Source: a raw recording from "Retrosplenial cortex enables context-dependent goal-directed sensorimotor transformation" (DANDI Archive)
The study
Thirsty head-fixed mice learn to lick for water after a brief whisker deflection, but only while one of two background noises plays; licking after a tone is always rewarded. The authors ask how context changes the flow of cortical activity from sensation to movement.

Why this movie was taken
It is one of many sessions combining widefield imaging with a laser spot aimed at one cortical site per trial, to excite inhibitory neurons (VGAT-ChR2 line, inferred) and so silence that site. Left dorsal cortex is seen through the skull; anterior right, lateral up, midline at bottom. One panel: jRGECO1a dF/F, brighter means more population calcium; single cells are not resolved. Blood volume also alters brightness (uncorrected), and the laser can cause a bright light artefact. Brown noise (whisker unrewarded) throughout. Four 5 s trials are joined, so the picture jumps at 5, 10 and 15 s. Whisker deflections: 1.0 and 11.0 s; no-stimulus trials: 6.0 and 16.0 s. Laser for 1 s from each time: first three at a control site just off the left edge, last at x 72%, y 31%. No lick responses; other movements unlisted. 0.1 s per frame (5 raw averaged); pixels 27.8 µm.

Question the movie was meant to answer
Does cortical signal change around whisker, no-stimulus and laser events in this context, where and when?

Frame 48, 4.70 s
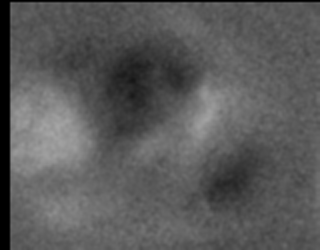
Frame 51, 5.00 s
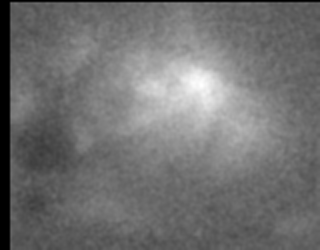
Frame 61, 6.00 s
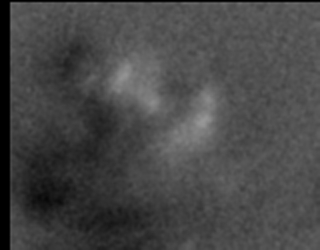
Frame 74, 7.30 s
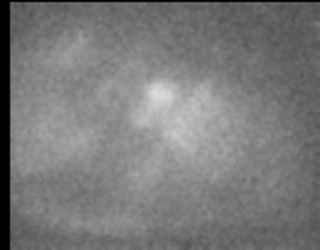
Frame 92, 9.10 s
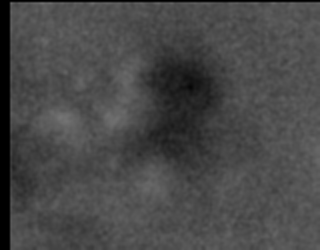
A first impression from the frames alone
A strong activation follows each laser offset by 0.4-0.5 s, in a different region each time. Lasers end at 2.0, 7.0, 12.0 and 17.0 s. The notes record the midline surge at 2.4-2.5 s, the strongest unstimulated oblique burst at 7.4-7.5 s and the large lateral burst at 12.4-12.5 s; at 17.5 s visual cortex and its anterior neighbour are strongly active, although that activity built up gradually. Direct rebound from silencing would be expected sooner and near the illuminated site, so a shared delay with a changing place suggests a brain-wide trigger (arousal, movement, or the mouse noticing the light go off) read out through whichever network is then excitable. Laser offset is fixed in trial time, so this could equally be a response-window or trial-timing effect, or chance among frequent bursts.

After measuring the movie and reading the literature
Cortex recovers when silencing light goes off
In two mice, average brightness across the cortex fell during the one-second silencing laser and came back after it, so the activity seen 0.4-0.5 s after light-off is probably in large part the end of silencing, though movement or a spontaneous burst could not be ruled out.

What is missing comes first. There is no face video, no opsin-negative jRGECO mouse, no laser-free trial from these sessions and no other laser duration, so the cause of the activity after light-off cannot be settled.

The timing the first reader saw is real. The strongest local signal peaks at 2.5-2.6 s in four of four trials, and no other shared time does better (p=0.0019, chosen after the fact) [12]. But only two of the four are broad surges after offset. Trial 3 is a local burst with almost no global rise, and trial 4 was already rising before the light went off [8,30]. Trials 1 and 2 look alike (r=0.66) [25], so the place does not change every time.

The stills hid the other half: cortex is darker during the laser. In the mean of eight no-lick trials from two mice, global signal falls from about 1.3% to -0.1%, starts back 0.1-0.2 s after offset and peaks at 0.5 s [25]. The rise is positive in eight of eight, including four of four outside this clip (p=0.0018), but in only four of eight lick trials, with a mean near zero [12]. This fits release from silencing; rebound after one second of it is known from spike recordings in this mouse line (PMC6892606 [26]). The first reader's brain-wide trigger is not required for the shared timing, yet is not excluded, because cortex outside the suppressed zone peaks as strongly [13].

In three of this clip's trials the beam was aimed at a control site said to lie outside the brain, and posterior-lateral cortex still fell by 1.7-4.2% in a mask drawn from other movies [30]. All four no-lick control trials of this mouse show it beyond the 5% limit of unlit stretches, and they differ from its four on-brain trials (p=0.029, the smallest possible) [30]. The second mouse has three control trials, all with licks. Their falls are within ordinary fluctuation and do not differ from its on-brain trials (p=0.607) [30]. So the claim is about one mouse. That light reaches opsin-bearing cortex is inference; a fixed effect of behaviour in no-lick trials remains possible.

Other measurements against me: laser-free footage of this mouse contains swings as large as the recoveries (none of seven passes its 99% limit); one of eight falls starts 0.1 s before the laser; two control trials end about 2.4 below their starting level [30]; overshoot above the pre-laser level is inconsistent [13]. 'Release' is therefore safer than 'rebound'. tdTomato shows no offset recovery in two control trials, but is one animal with a movement-like shift and no calcium signal [11,30].

The paper's passages call these trials non-stimulated and do not discuss offset [10,14,24]. Averaging all control no-lick trials per mouse to offset, with opsin-negative mice, would decide it.

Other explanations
1. Brain-wide trigger at light-off (arousal, movement, noticing the light end; first reader's view): 0.2 as main cause. For: trials 1-2 activate midline and oblique areas outside the suppressed zone [7,13]. Against: average climb starts 0.1-0.2 s after offset [25], and the posterior mask recovers more than the rest in 6 of 7 control trials [30]. tdTomato cannot exclude it, having no calcium signal.
2. Response-window end, also 2.0 s: 0.05. After the one laser-free no-stimulus trial the change is +0.25 [12]; n=1, coarse.
3. Chance among frequent bursts: 0.15 overall, and likely for trial 3's local burst. Against: 4 of 4 no-lick trials outside this clip rise [12]. For: 15.5% of frames hold a burst, and laser-free swings can be as large [12,30].
4. Laser light artefact: unlikely for the fall. The known artefact is bright, as red disks at several on-brain spots [11]. tdTomato control trials fall in the same mask by 0.90 and 0.83, but the rest of the field falls as much (1.56, 0.94), with no offset recovery (-0.01, -0.00) [30].
5. Haemodynamics: uncorrected; a contribution to the tail is possible.

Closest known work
Nearest: PMC6892606 (Li et al. 2019; opened, passages and rebound section read [18,26]). Same: awake VGAT-ChR2 mice, 1 s silencing, rebound decaying over hundreds of ms, inhibition spreading >1 mm. Differs: spikes, rebound measured near the laser, deliberate on-brain light. Left as new here: only the cortex-wide view of recovery, and possible suppression by a nominally off-brain control beam in one mouse.
PMC12369306 (opened, passages [27]): rebound in V1 grows with network drive; anaesthetised, electrodes, interneuron subtypes.
PMC7329331 (opened, passages [19]): macaque V1, rebound rare (2 of 18 sites), so rebound is not universal.
PMC8457825 (opened, passages [20]): distal side effects of silencing; GtACR2, no rebound in the passages read.
PMC13313688 (source, opened, passages [10,14,24]): same data, offset not reported in the passages found.
Two searches for control-beam leakage found nothing close [22,29]; that is a limited search.

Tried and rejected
Stable recovery pattern across trials: weak (control-control r=0.24, on-site 0.16; control fall r=0.52) [11]. The within-trial fall/recovery correlations share laser frames and masks chosen on the same trial, so they are biased; the out-of-sample mask replaces them [30]. Consistent overshoot: not found [13]. Rise in lick trials: none as a group [12]. Replication of the control effect in PB188: failed [30]. Pooling both mice (p=0.012, 0.031 [13]) treats trials as independent and mixes mice; replaced by within-mouse tests. Motion: fine-texture contrast is unchanged by phase (0.126-0.132 in this clip) [30], but real image shift cannot be measured from dF/F. My first draft counted the control effect as 7 of 7 in two mice and gave release 0.75; both narrowed.

Could processing make it? The per-pixel percentile is one constant for the clip, so it cannot create within-trial steps. 5-frame averaging blurs by 0.1 s only. Clipping shrinks falls. Trial joining is at 5-s marks, away from offset. The authors' dF/F uses a session-wide baseline [10], a constant too. Excerpting matters most: each movie holds four chosen trials, too few for averages.

